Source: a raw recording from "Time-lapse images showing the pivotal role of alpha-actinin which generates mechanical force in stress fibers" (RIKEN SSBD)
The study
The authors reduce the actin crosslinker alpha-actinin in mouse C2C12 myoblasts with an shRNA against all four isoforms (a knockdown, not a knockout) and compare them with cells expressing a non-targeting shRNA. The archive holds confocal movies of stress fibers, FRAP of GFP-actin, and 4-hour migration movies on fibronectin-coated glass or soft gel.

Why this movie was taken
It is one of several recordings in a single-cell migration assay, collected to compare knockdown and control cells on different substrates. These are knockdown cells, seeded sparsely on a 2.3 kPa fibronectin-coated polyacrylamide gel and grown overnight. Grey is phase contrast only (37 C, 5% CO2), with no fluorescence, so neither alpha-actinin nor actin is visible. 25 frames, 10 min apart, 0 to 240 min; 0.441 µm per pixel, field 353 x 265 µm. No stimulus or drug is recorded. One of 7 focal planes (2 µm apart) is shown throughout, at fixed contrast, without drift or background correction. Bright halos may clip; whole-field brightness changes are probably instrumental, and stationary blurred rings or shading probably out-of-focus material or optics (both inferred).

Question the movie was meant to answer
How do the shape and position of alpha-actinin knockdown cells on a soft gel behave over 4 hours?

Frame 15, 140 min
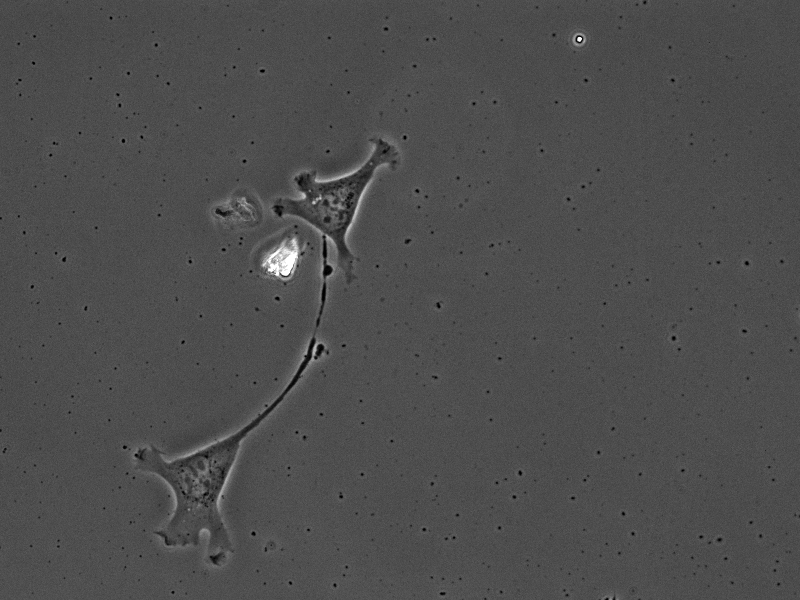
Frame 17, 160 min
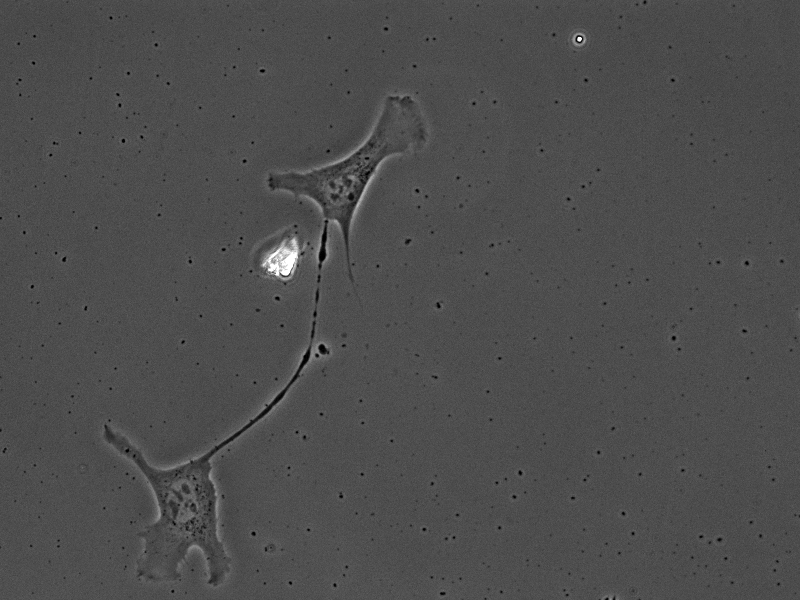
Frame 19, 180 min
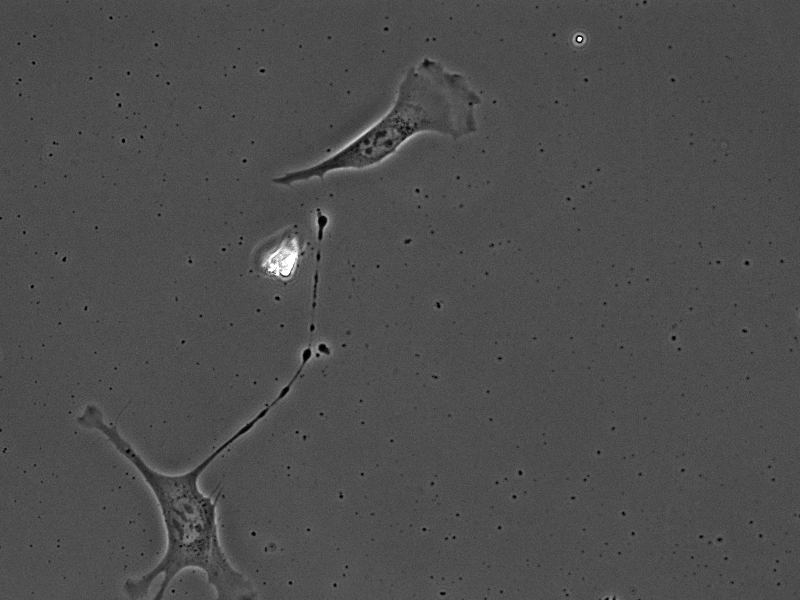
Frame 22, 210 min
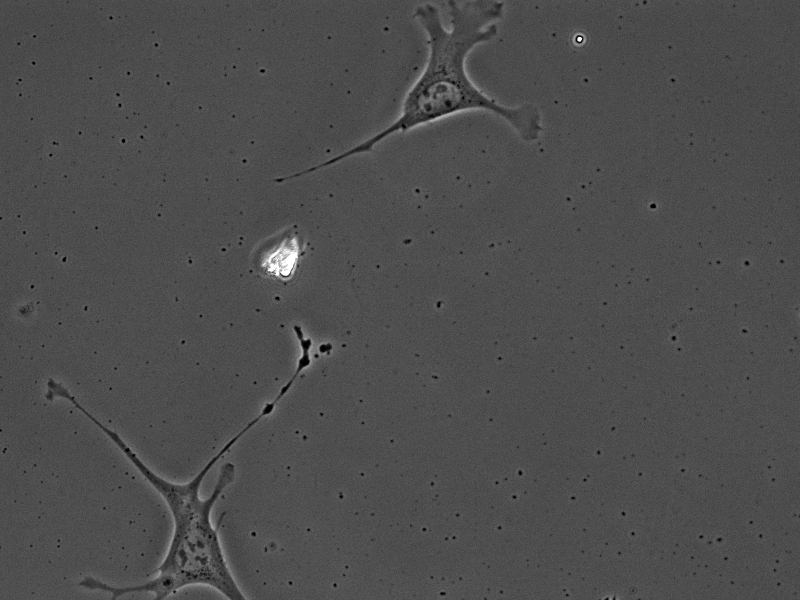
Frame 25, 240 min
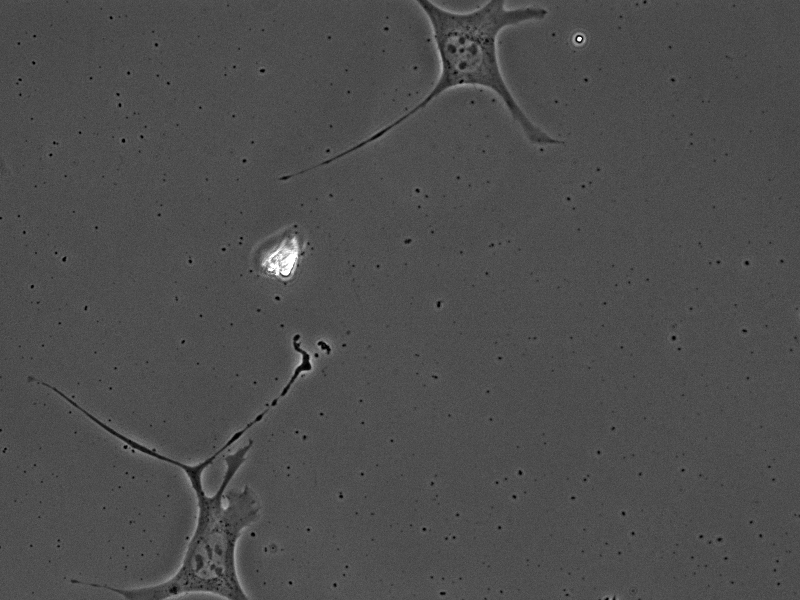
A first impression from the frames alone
A severed process stops retracting and regrows a spiky, curled end far from the cell body. Seen: after the link is lost, the free end retracts to the old bend by 220 min, turns spiky at 230 min and carries a curled projection about 12 µm long at 240 min. The process behind it is thin and beaded, and no broad lamella leads out to the end. Inference: the stump may keep enough actin machinery to protrude locally after a pause, like a severed neurite making a new growth cone. A passive alternative is that slack membrane, or a midbody-derived remnant, buckles and curls as tension is lost. The spikes before the curl favour activity but rest on one frame. Nothing here links this to low alpha-actinin.

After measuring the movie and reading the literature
A torn cell strand shortens, then re-extends
In one dividing mouse muscle precursor cell, the loose end of a broken strand shrank, bristled and then lengthened again by about 9 µm in a curl in the last frame; one broken strand and one intact tail in control movies also re-extended, so this looks ordinary, and whether it was active growth is untested.

What cannot be settled comes first. The movie has no actin label, one focal plane, 10-min frames and ends at the key moment, so active growth cannot be told from passive unfolding. The counts are also small: one severed end here, re-extended in one frame.

Two daughters of a knockdown myoblast stay joined by a long thin process until about 170-180 min. After it parts, the lower daughter's piece shortens towards an old bend, and the reader noticed that its end turns spiky and then curls out.

The event is real. With drift no more than 0.1 px and constant focus, the path to the tip shortens from 97.7 µm at 180 min to 39.0 at 220 and 38.2 at 230, then measures 47.4 at 240 min. The curl is 11-13 µm long, though the straight-line gain is only 4 µm. Spikes at 230 min are visible when enlarged. The end was never at rest: from 190 to 210 min it is lobed and bent, with an arm of about 18 µm above the bend at 210 min. The pause is a single interval.

Is it active? Slightly more likely than not. Against it, the arm at 210 min already held enough material, a blurred spike suggests some of it was off the gel, and because the path is a projection, an upright arm at 230 min would look short. A separate dark clump also changes shape at the same two steps, while a small dot and the bright debris do not.

The other movies make the event look ordinary. I found three severed ends in all, and two of three re-extended. In a non-targeting control (NT_0204_6) the stump forms a knob, opens a lamella and advances 4.9 and 5.6 µm in two frames until it meets the fragment opposite; this break was not between sisters, and the stump lay nearer its cell body. In knockdown 0204_6 the separated end stays pointed. In control NT_0207_6 an intact tail tip extends 16.7 µm and then withdraws 25.2 µm. A knockdown side branch in 0204_7 retracts and is lost. Re-extension therefore occurs without the knockdown in at least one control stump; whether the knockdown changes its frequency is untested.

The record does not mention the event, and the likely source paper could not be opened. The nearest paper I opened shows filopodia coiling and buckling through actin twist. What is left is a new setting for known protrusive behaviour, seen once. Actin labels, all focal planes and faster frames after laser cutting would decide it.

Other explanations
1. Passive rearrangement (slack membrane or a folded arm buckling, swinging or unfolding, perhaps with local fluid movement): about 35%. For: enough material in the 210 min arm; blurred parts; the nearby clump changes at the same steps. Against: the end is a compact knob at 220-230 min and in-plane path rises afterwards; the dot and bright debris stay put. A vertical arm at 230 min that lay down by 240 min is not excluded.

2. Midbody or migrasome-like remnant, or debris joining the stump: about 7%. For: beads and a clump lie nearby. Against: the curl is continuous with the stump and the clump remains separate.

3. Effect of low alpha-actinin: about 2%. No evidence for it; with 1 control severed end the movies cannot exclude it statistically.

4. Imaging artefact: about 1%.

Bead flow refilling the tip could serve either main account. Dark signal at rows 340-370 rose from 5831 to 9800 between 230 and 240 min without a fall in neighbouring rows (4709 to 4951; 5887 to 6829), but this is not mass, so it is undecided.

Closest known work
Nearest opened: PMC8960877: filopodia bend, buckle and coil by actin twist while growing and shrinking, within minutes, in several cell types. Same: a thin projection that curls. Differs: intact filopodia with labelled actin, not a severed thicker process on a soft gel. Left as new: only the setting, a broken post-division strand in a myoblast, with n=1 and no mechanism.

PMC11347286 (opened): review with alpha-actinin knockdown C2C12 cells on 2.3 kPa gel. Differs: traction and proposed migration effects; the passages read do not mention severed processes.

PMC10854604 (opened): cut human neurites; says peripheral neurons can regenerate. Differs: neurons; no imaging of regrowing tips in the passages read.

PMC7617726, PMC9950420 (not opened; abstracts): swellings on retraction fibres. Same: beading. Differs: no re-extension in the abstracts.

PMC4766498 (not opened; abstract): fibroblast edges switched between protrusion and retraction by drugs. Differs: induced, not severed processes.

The search covers titles and abstracts only.

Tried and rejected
Automatic skeleton tracing broke at gaps between beads; replaced by a cost path to hand-picked tips. Automatic tips in NT_0207_6 jumped between beads at frames 12-18; only the 180-200 min steps are used. Dark area and summed darkness were rejected as mass measures because of clipping and halos. Drift, focus change and global brightness were rejected as causes. Not possible here: the 7-plane stack, actin or adhesion labels, faster frames, frames after 240 min, matched severed ends in number.

